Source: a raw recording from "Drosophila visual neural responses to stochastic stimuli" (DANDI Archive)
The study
The authors alter ion channel expression in single cell types of the fly motion-detection circuit and ask how input timing sets speed tuning. Direction-selective T4 (light edges) and T5 (dark edges) cells compare signals from neighbouring points in space. T4 receives excitation from Mi1 and Tm3 and inhibition from Mi4 and CT1.

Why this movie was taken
It belongs to a set imaging T4 and T5 in manipulated and control flies. This living female fly overexpresses the potassium channel slowpoke in Mi1; T4 and T5 carry GCaMP6f (brighter when calcium rises). Left: fluorescence, fixed contrast. Right: dF/F against each pixel's 25th percentile in the clip, -32.4% (black) to +169.6% (white). The clip covers 0 to 59.69 s of a longer recording, 195 frames, each averaging 4 raw frames; times assume 13 Hz (a header says 3 Hz, taken as an error). Smoothed by 1 px; apparently already motion-corrected, so black margins and jumps can occur; no bleaching correction. Stimuli during the clip are not stored; horizontal stripes or uniform flicker are probably stray stimulus light. Scale not recorded; orientation may be rotated or mirrored.

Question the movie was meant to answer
When and where does calcium change in T4 and T5 neurons during the session when Mi1 overexpresses slowpoke?

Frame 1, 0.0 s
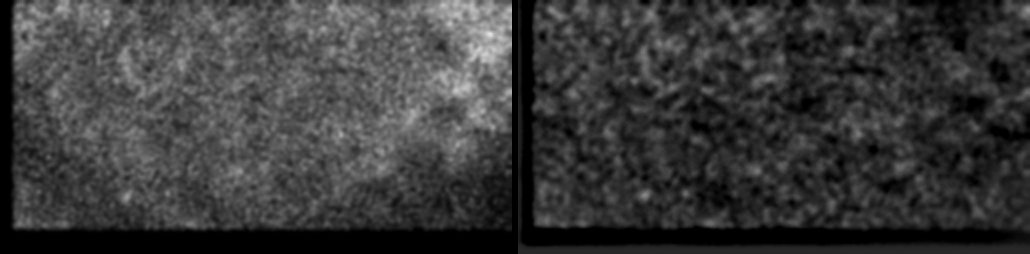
The tissue is a mat of fine T4 and T5 processes in the fly's optic lobe, probably their axon terminals in the lobula plate, although this frame does not resolve layers or single cells. In other work, T4 dendrites in the medulla combine excitation from Mi1 and Tm3 with differently timed inhibition from Mi4 and CT1, so each cell responds best to a light edge moving one way. T5 does the same for dark edges using other inputs, and both send axons to direction-specific lobula plate layers. A preferred edge should raise calcium in the terminals, and GCaMP6f would brighten.

Slowpoke is a calcium-activated potassium channel. Extra copies in Mi1 probably repolarise it sooner, changing the timing or strength of one T4 input and hence T4's speed tuning. T5 lacks direct Mi1 input, so it should be less affected, but the shared label cannot separate the two here.

For now the population sits close to its resting calcium. The dF/F is low and grainy throughout, with no coherent group of active terminals, and its small bright patches are no larger than expected from photon noise. The brighter fluorescence at one edge has no matching dF/F rise, so it more likely reflects denser processes or more indicator than activity.

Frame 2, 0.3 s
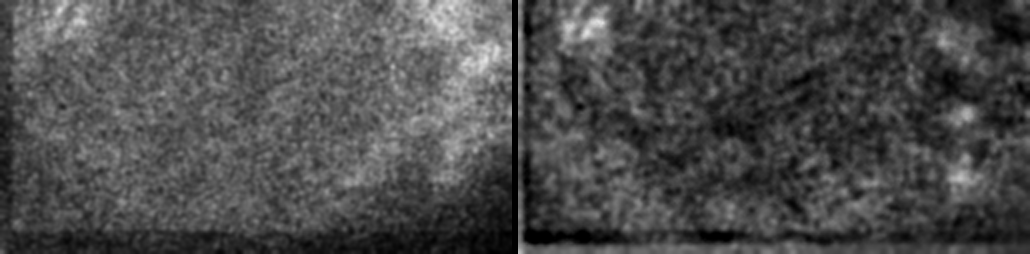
The fly's brain has moved within the first 0.3 s, so partly different T4 and T5 processes now fill the view and no calcium rise can be claimed. Matching the densely labelled border to the first frame puts the tissue more than a tenth of the imaged height away from where it was. One compact cluster in a corner of the neuropil is brighter in both fluorescence and dF/F, and two or three smaller patches stand out near the opposite border. A shift that large would carry labelled processes from beyond the field's edge into view and slide bright border structures across darker places, so displacement is the better explanation.

Away from those places most of the population shows no coherent rise and stays near rest. GCaMP6f can rise this fast, so small calcium changes could be hidden beneath the movement. Nothing here separates T4 from T5 or shows an effect of slowpoke in Mi1.

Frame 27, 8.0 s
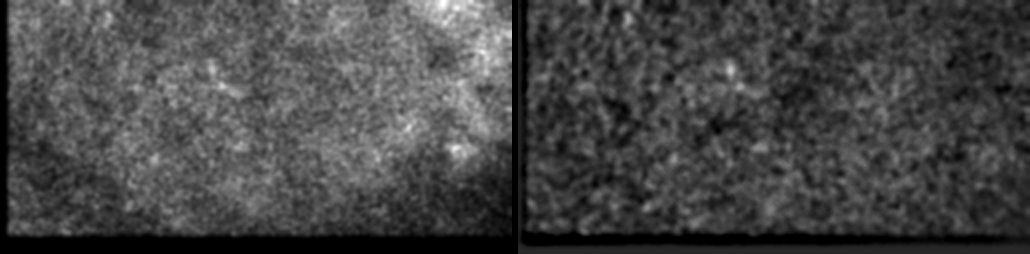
The T4 and T5 population stays near resting calcium over these eight seconds, with no rise shared across the neuropil. The corner cluster and the patches by the densely labelled border strengthened until about 1.5 s, beside dark counterparts, while the brain was still about a tenth of the imaged height out of place. They faded as it slid back and were gone by 2.8 s, so they are labelled processes displaced by movement. A faint straight process along the lower edge is visible at 3.1 to 3.4 s with the tissue back in position; it may be a resting neurite or a weak response.

One better candidate appears at 8.0 s: a short, apparently branched process inside the neuropil brightens in both fluorescence and dF/F while the tissue is within about one percent of the imaged height of its usual position. This could be calcium entering one T4 or T5 terminal, or a few neighbours, driven by local contrast or spontaneous. It was not evident at 6.8 s, so its persistence is untested, and a small focal shift remains possible.

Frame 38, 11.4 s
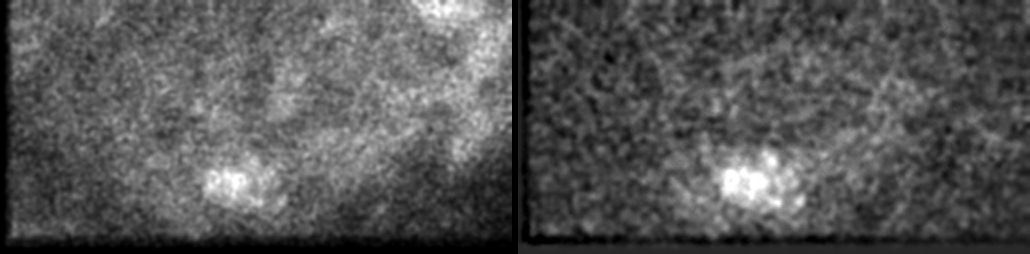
A neighbouring group of T4 and/or T5 processes near the lower edge of the neuropil fires a strong calcium response, probably to a visual stimulus. A short streak lights there at 11.1 s, and by 11.4 s it has grown into a compact cluster near the top of the dF/F scale, with a fainter rise along a diffuse band toward the densely labelled border. The border itself has moved by less than two percent of the imaged height, so sliding tissue cannot account for it. Five other flies of the same dataset, recorded from the same point in their sessions, also show bursts of terminal activity between about 9 and 13 s, which points to a shared stimulus. Their background brightens between 8 and 10.5 s, probably stray light, so a light edge and hence T4 is the likelier driver. Retinotopic neighbours would depolarise together and admit calcium through voltage-gated channels.

The small process from 8.0 s peaks at 8.6 s and then fades in place over about 1.5 s once the brain's shift at 9.2 s is allowed for, as a calcium transient should. The border patches at 9.2 s come with that shift and are probably motion. Nothing yet shows an effect of slowpoke in Mi1.

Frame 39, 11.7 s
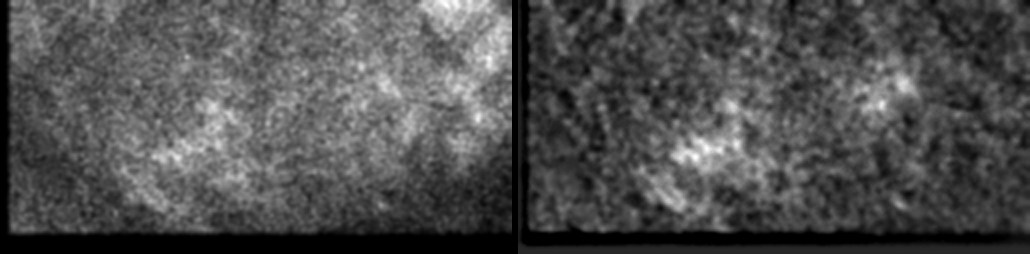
Calcium activity is passing from the terminals at the lower edge to their neighbours further inside the neuropil. The original cluster falls to a bit under a third of its peak within about 0.3 s, while dimmer, streaky groups of T4 and/or T5 processes brighten beside it and a separate patch appears closer to the densely labelled border. The tissue has slid by about three percent of the imaged height, whereas the centre of activity has advanced by about seventeen percent, so sliding cannot carry the pattern. A stimulus crossing neighbouring receptive fields would recruit retinotopic terminals in turn in this way.

The fall is quick but not too quick for calcium. Terminals in other flies of this dataset typically drop to about half in the same interval, and some drop to a quarter. A half-decay near 0.3 s is implied for GCaMP6f in hippocampal dendrites (PMC5138832). The border matches its usual pattern a little less well here, so a small depth change may have sharpened the loss.

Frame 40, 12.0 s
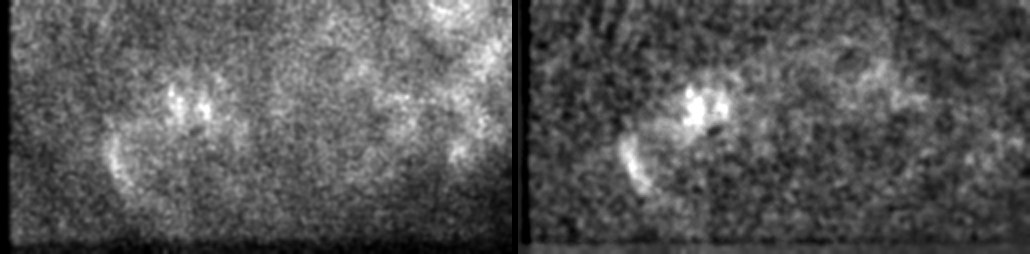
The wave of T4 and/or T5 activity reaches terminals deeper in the neuropil. The streaky group from 11.7 s gives way to a sharper two-lobed cluster, bright in fluorescence and at the top of the dF/F scale, and a slender curved process now stands out beside it, perhaps one neurite or a small bundle carrying the same response. The patch toward the densely labelled border fades into a diffuse arc. A stimulus edge crossing the visual field would activate terminals in this order, because T4 and T5 terminals form a topographic map of visual space in the lobula plate (PMC5047565).

The brain is moving too, by about three percent of the imaged height since 11.7 s. After allowing for that, the centre of activity has still advanced by more than a tenth of the imaged height, along the same path it took from the lower edge. Movement therefore blurs the response but does not explain where it goes. A modest change of depth could add to the new shapes.

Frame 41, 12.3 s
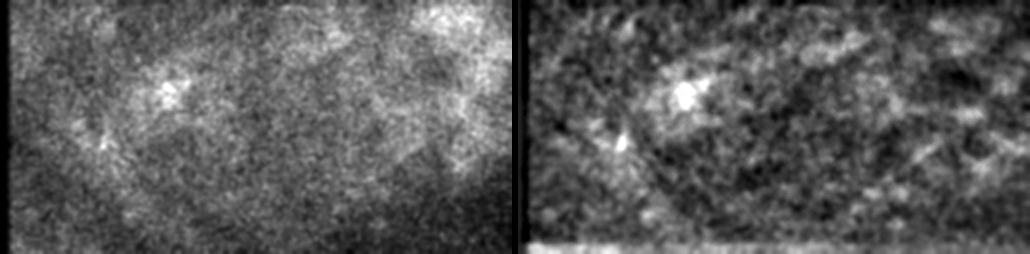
Calcium activity keeps advancing through the T4/T5 terminals while the brain shifts beneath the field. The main lobe looks as if it stays in place, near the top of the dF/F scale. But the tissue has moved by about four percent of the imaged height since 12.0 s, and relative to that tissue the activity has stepped on again in the same direction. The terminals that were brightest at 12.0 s have dropped to about forty percent of their peak, so a fading response there overlaps a new one in their neighbours. A stimulus still crossing neighbouring receptive fields would do this.

The slender curved process has lost most of its length, leaving a small spot near one end, either because its calcium is clearing or because part of it has left the plane. The light and dark patches side by side at the densely labelled border, and the bright strip at the registration margin, are displacement rather than new activity.

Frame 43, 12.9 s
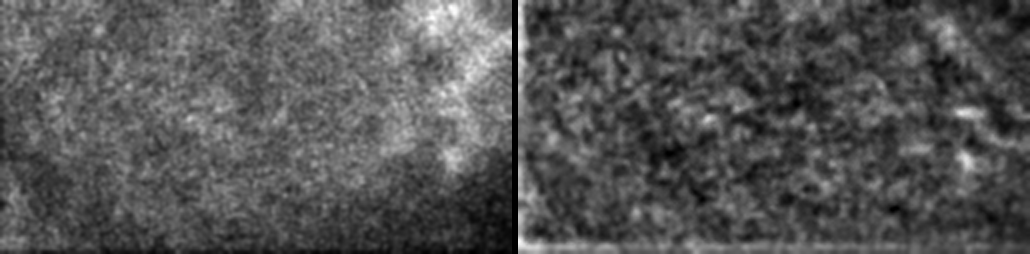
The sweep of activity leaves this part of the T4/T5 map, and the deep processes fall back toward resting calcium. At 12.6 s the response is a pair of compact spots with a diffuse tail, further along the path than before, with a slender curved process bright again beside it. From 11.4 to 12.6 s the centre of activity has crossed more than half of the imaged height, about ten times further than the brain moved. By 12.9 s both have dropped into the surrounding grain. The border holds the same offset at 12.6 and 12.9 s, so the loss is not the brain sliding back; the stimulus probably ended or passed on, and calcium cleared. The drop is steep for GCaMP6f, so a small depth change may have helped.

Two small patches by the densely labelled border outlast the deep groups, with dark areas beside them. They fit the tissue still lying a few percent of the imaged height out of place, so they are probably displaced structures rather than active terminals.

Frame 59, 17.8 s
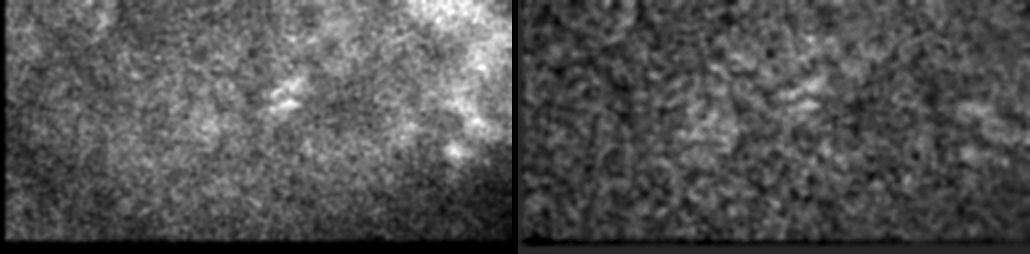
One group of T4 and/or T5 terminals deep in the neuropil begins to raise its calcium, while the rest of the population stays near rest. The site shows only its baseline contrast until 16.3 s, rises from about 16.6 s, and by 17.8 s appears as two short, roughly parallel processes, clear in fluorescence and moderate in dF/F. The tissue is within about one percent of the imaged height of its usual place at 17.8 s, and the border pattern matches well, so calcium entering neighbouring terminals is more likely than a focal shift. The cause could be local contrast in the scene or spontaneous activity.

The patches by the densely labelled border rise in dF/F at 13.8, 15.4 and 16.9 s and fade at 14.5 and 16.3 s. The brain is a few percent of the imaged height out of place for much of that time, and the main border spot stays bright in fluorescence throughout, so this is a strongly labelled process shifting slightly rather than a terminal firing repeatedly.

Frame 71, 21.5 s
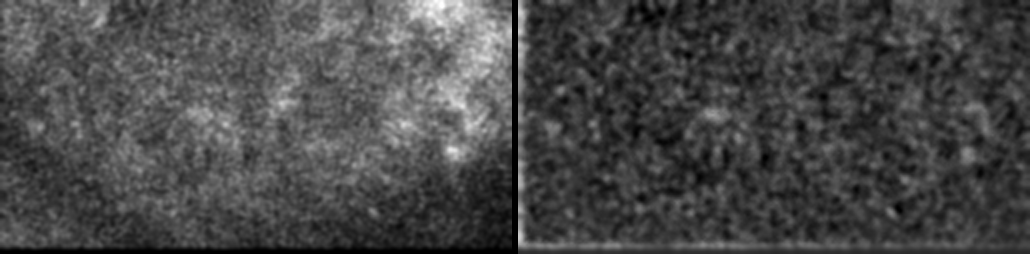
The deep group of T4 and/or T5 terminals keeps its calcium raised for over three seconds, rising and falling several times, while most of the population stays quiet. The two parallel processes from 17.8 s blur by 18.2 s, form a compact patch by 19.1 s, weaken at 19.7 s, return strongly at 20.3 s and fade through 20.9 s. Measured against the tissue around it, the site never drops fully to its earlier baseline: it keeps over half its peak contrast at 19.7 s and about twice its resting contrast at 21.5 s. That fits repeated or sustained calcium entry with incomplete clearance between peaks, whether from a flickering or moving stimulus or from spontaneous activity.

The tissue stays within about two percent of the imaged height of its usual position throughout, and the border pattern matches as well in the dim frames as in the bright ones. Movement sideways is therefore too small to hide the site, and a focal shift is less likely, though very small depth changes cannot be excluded.

A fainter neighbouring patch brightens at 19.1 s and lingers at 21.5 s, too close to the grain to be more than a weak candidate.

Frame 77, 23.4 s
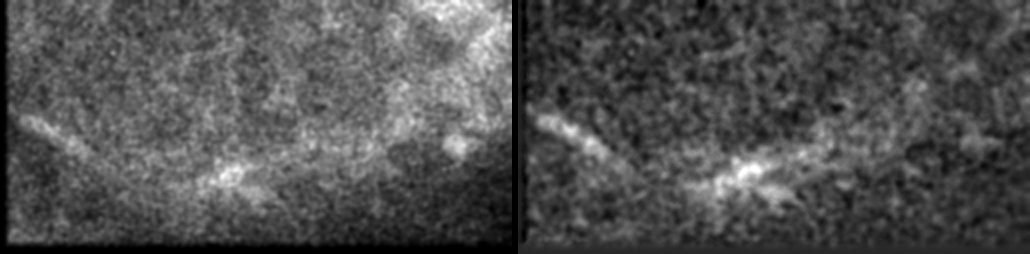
The deep T4/T5 terminals fire again, and then a second group along the lower edge of the neuropil responds. At 22.5 s the same deep site that has been active since about 17 s brightens, with a smaller spot beside it. It fades in place through 22.8 and 23.1 s while the tissue stays still, as calcium clearing over several tenths of a second would.

By 23.4 s the deep group is close to rest, while a straight process and a long band along the lower edge stand out in both fluorescence and dF/F. The tissue has shifted by under two percent of the imaged height, far less than the size of the band. The brightest part of the band is also the very place that lit at 11.4 s, so these are probably the same terminals reactivated. Five other flies of the dataset, recorded from the same point in their sessions, are active within this period too. Their background darkens between about 22 and 25 s, which, if it is stray light, suggests that a dark edge crosses the screen and that T5 terminals contribute.

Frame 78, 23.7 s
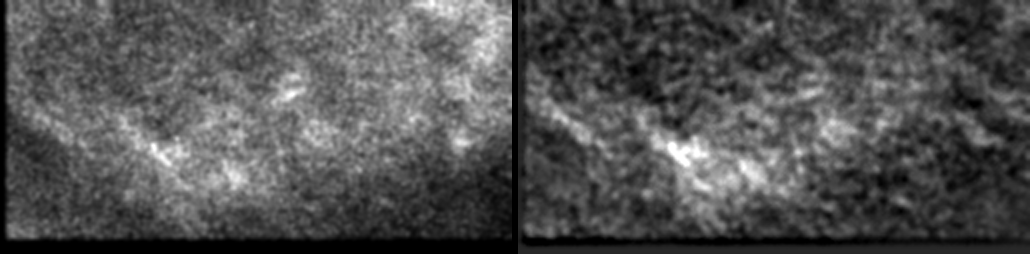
T4 and/or T5 activity spreads widely along the lower edge of the neuropil, one of the broadest responses so far. A branched cluster with fine strands fanning below it now joins the 23.4 s group, where the tissue had been near rest, and reaches the top of the dF/F scale. The core of the earlier band stays lit in place, at least as strong as before once the brain's small shift is allowed for, so the newcomer is added to the response rather than replacing it. The deep site begins to brighten again in fluorescence, with only a modest rise in dF/F.

The brain is moving, by about three percent of the imaged height, which accounts for the straight process lying slightly displaced. It does not account for activity covering a much larger area. Several neighbouring receptive fields recruited within 0.3 s would fit a stimulus edge crossing this part of the visual field, and two other flies of the dataset peak within about 0.3 s of this moment. A small depth change could still add to the pattern.

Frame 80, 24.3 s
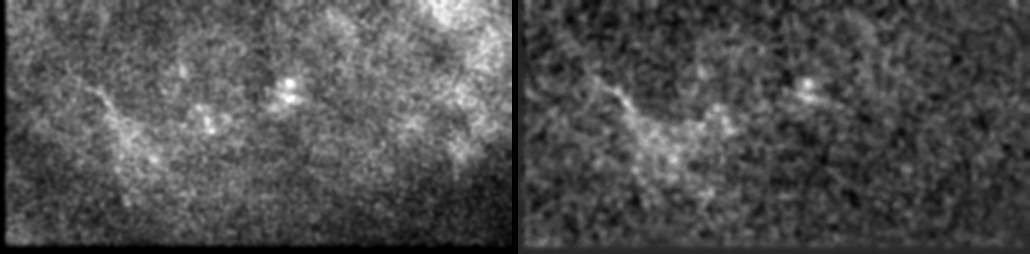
The response passes from the lower edge to the deep T4/T5 terminals while the edge group clears. The deep site peaks at 24.0 s in fluorescence and dF/F, then falls by nearly half into two compact spots in the same place by 24.3 s. A second patch toward the densely labelled border appears at 24.0 s and has dropped to about a quarter by 24.3 s, a fast fall that the quickest terminals in other flies of the dataset also show. The site at the lower edge that was bright at 23.7 s drops to about a quarter at 24.0 s. Calcium entering one retinotopic group as it clears from another is the simplest reading, because the brain has shifted by only a few percent of the imaged height and is back in position by 24.3 s.

The edge cluster shrinks to one core, then gives way to a slender process fanning into a diffuse brush, perhaps neurites that still hold calcium.

The edge site is the same one that lit at 11.4 s, about 12 s earlier, but the terminals that followed it then were different: the present deep site stayed at baseline at 12.0 to 12.6 s. That fits two stimuli that share part of their path better than one movement repeated exactly.

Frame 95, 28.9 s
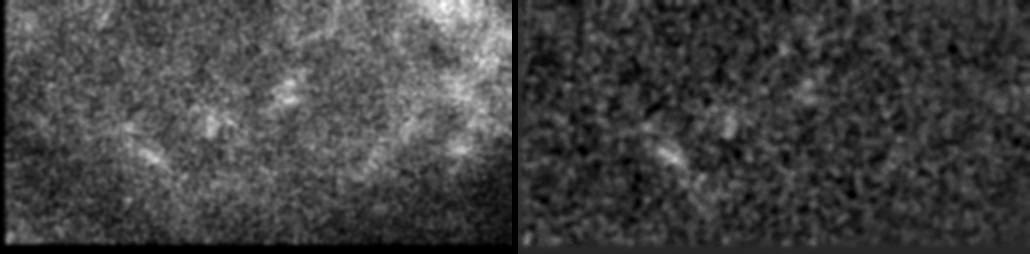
The deep T4/T5 terminals hold raised calcium for more than four seconds, while a process along the lower edge also stays bright. The site keeps two to six times its early resting contrast throughout, as a compact, sometimes ring-like structure, perhaps a bouton or a tight group of terminals. It is strongest at 26.5 to 27.4 s, dips at 28.0 s, recovers at 28.3 s and is weaker at 28.9 s. A single brief transient would not last this long, so sustained or repeated calcium entry fits better.

The brain is unusually still here: it stays within about one percent of the imaged height of its usual position, and the border pattern matches as closely as at any time so far. A changed imaging depth is therefore not needed to explain the persistent structures.

The edge brush sharpens into a straight process by 25.2 s, gains a thin extension along the neuropil edge at 25.8 s, then shortens to a bright segment that persists to 28.9 s. This could be calcium retained longest in one stretch of neurite or bundle after the stimulus, although a brightly labelled neurite at rest would also persist.

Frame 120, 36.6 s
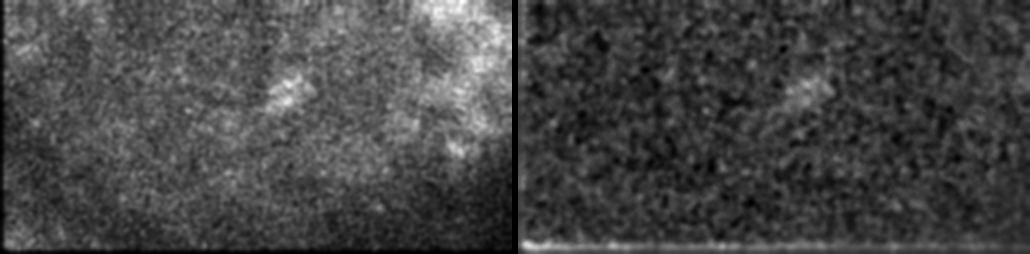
The deep T4/T5 terminals rise and fall repeatedly, and around 34.5 s activity sweeps from them toward the lower edge of the neuropil. The deep site is ring-like at 30.2 s, resolves into several bright spots at 31.4 s, falls close to rest by 32.6 s and returns near the top of the dF/F scale from 33.5 to 34.2 s, together with a patch beside it and the straight edge process.

At 34.5 s a V-shaped band links the deep site to the edge process. At 34.8 s the deep site is nearly dark and a cluster of spots lights between it and the lower edge. At 35.1 s only a diffuse glow remains, still nearer the edge, and by 35.4 s all is at rest. The activity crosses about half of the imaged height in under a second while the brain moves by no more than about two percent, so this is a calcium wave through neighbouring terminals, running opposite to the one at 11.4 to 12.6 s. The cluster at 34.8 s clears faster than is usual for GCaMP6f, which leaves a slight depth change possible. In five other flies recorded from the same point in their sessions, the background brightens between about 32 and 34 s and their terminals burst, so a light edge seen by T4 is the probable cause.

The deep site recovers from 36.0 s and is moderately bright at 36.6 s.

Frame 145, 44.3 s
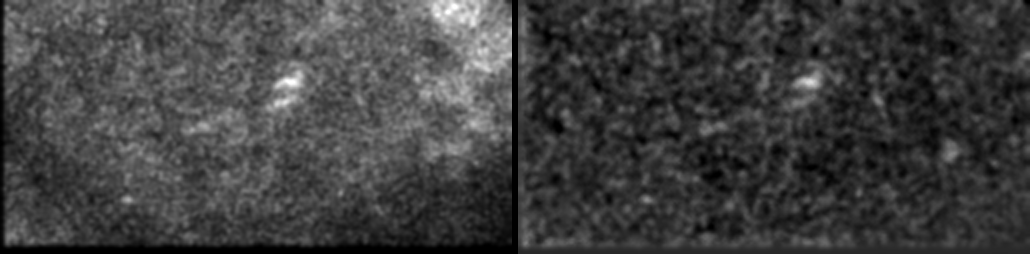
The deep T4/T5 terminals go through two bouts of raised calcium, fall to rest and then return, while most of the population remains quiet. The patch from 36.6 s sharpens into spots by 37.8 s, but the site is almost gone at 38.5 s. It recovers as one main spot at 39.1 s, peaks at 40.0 to 40.3 s, looks ring-like at 40.6 s, fades through 41.8 s and is at rest from 42.5 to 43.4 s. By 44.3 s it is back as two short, roughly parallel processes. Calcium entering, clearing and entering again in the same terminals could do this, and each gap is long enough for GCaMP6f to fall.

The site always reappears in the same place, and the tissue usually stays within about one percent of the imaged height of its usual position, including when the site is dark at 38.5 and 43.1 s. The patches beside dark streaks at the densely labelled border at 41.8 s come with a brief shift of about three percent and are displacement, but the site was already fading. Its change between spots, ring and bars may be different neighbouring terminals taking turns, with small depth changes contributing. No shared burst marks this interval, so the drive is either a local feature of the scene or spontaneous.

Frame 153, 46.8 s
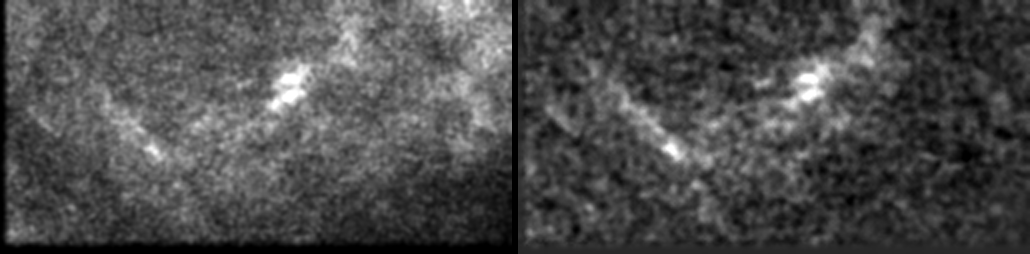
After more than a second of quiet, several groups of T4 and/or T5 processes brighten almost together, probably in response to a visual stimulus. The deep site tightens at 44.6 s, falls through 45.2 s and rests through 46.2 s, while the brain stays within about two percent of the imaged height of its usual position, so that loss is more likely calcium clearing than movement. A straight process near the neuropil edge appears faintly at 46.2 s and strengthens at 46.5 s, with two small deep spots. By 46.8 s the deep site is back as two short bars near the top of the dF/F scale, with a diffuse band running toward the densely labelled border. The bright part of the straight process lies further along the same line.

The tissue is still in position when the straight process first lights, and it shifts by only about two percent as the response broadens, so movement accounts for little of it. In five other flies of the dataset, recorded from the same point in their sessions, the background darkens between about 46 and 48 s, and terminals in several of them burst near 46.5 s. If that background is stray light, a dark edge seen by T5 is the likelier drive.

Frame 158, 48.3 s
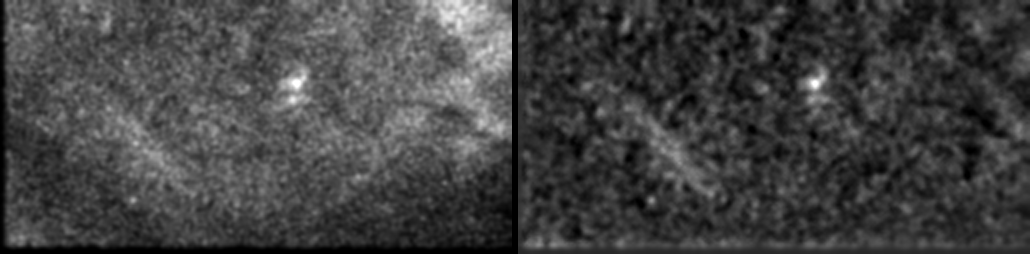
The broad T4/T5 response reaches the lower edge of the neuropil at 47.1 s and then breaks up, with different groups clearing at different rates. The band beside the deep site fades as a patchier glow appears lower down near the end of the straight process. It includes the same edge terminals that lit at 11.4 and 23.7 s, matched in place once tissue shifts are allowed for. They drop to about a third by 47.4 s, which is quick but within the range seen in terminals of other flies. Activity passing between retinotopic neighbours, driven by a moving stimulus, explains the order.

The straight process instead stays close to its peak for about half a second, then dims more steeply to a faint streak by 48.3 s along much the same line, as calcium clearing from a neurite or bundle would. The deep site holds its brightness through 48.0 s and then weakens to one main spot, still well above rest.

The brain is displaced by about four percent of the imaged height at 47.1 s and stays slightly offset afterwards, so it does not move when most groups disappear. Small depth changes could still alter their shapes.

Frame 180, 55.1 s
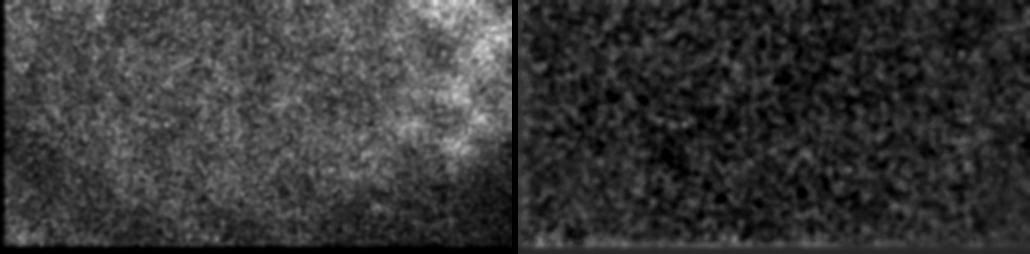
The T4 and T5 population returns to near-resting calcium and stays quiet, with its last two bright sites fading at different times. The deep terminals dim through 49.5 s, flicker up briefly at 50.2 s, and are at rest by about 51.5 s apart from a weak trace in fluorescence around 52.6 to 53.2 s. The tissue stays within about two percent of the imaged height of its usual position, so a fall in calcium explains the dimming better than movement.

The straight process narrows and sharpens at 49.5 s, spreads again by 50.5 s and is almost gone by 51.7 s. About five seconds of visibility since it first lit is too long for one brief GCaMP6f transient, so sustained or repeated calcium entry fits, perhaps with slight changes of focus that alter its sharpness.

The neuropil is at its quietest of the clip by 55.1 s. The five other flies of the dataset are also near rest from about 50 to 55 s, with their background low, so a shared pause or a uniformly dark screen is a likely reason, although the stimulus record is missing.

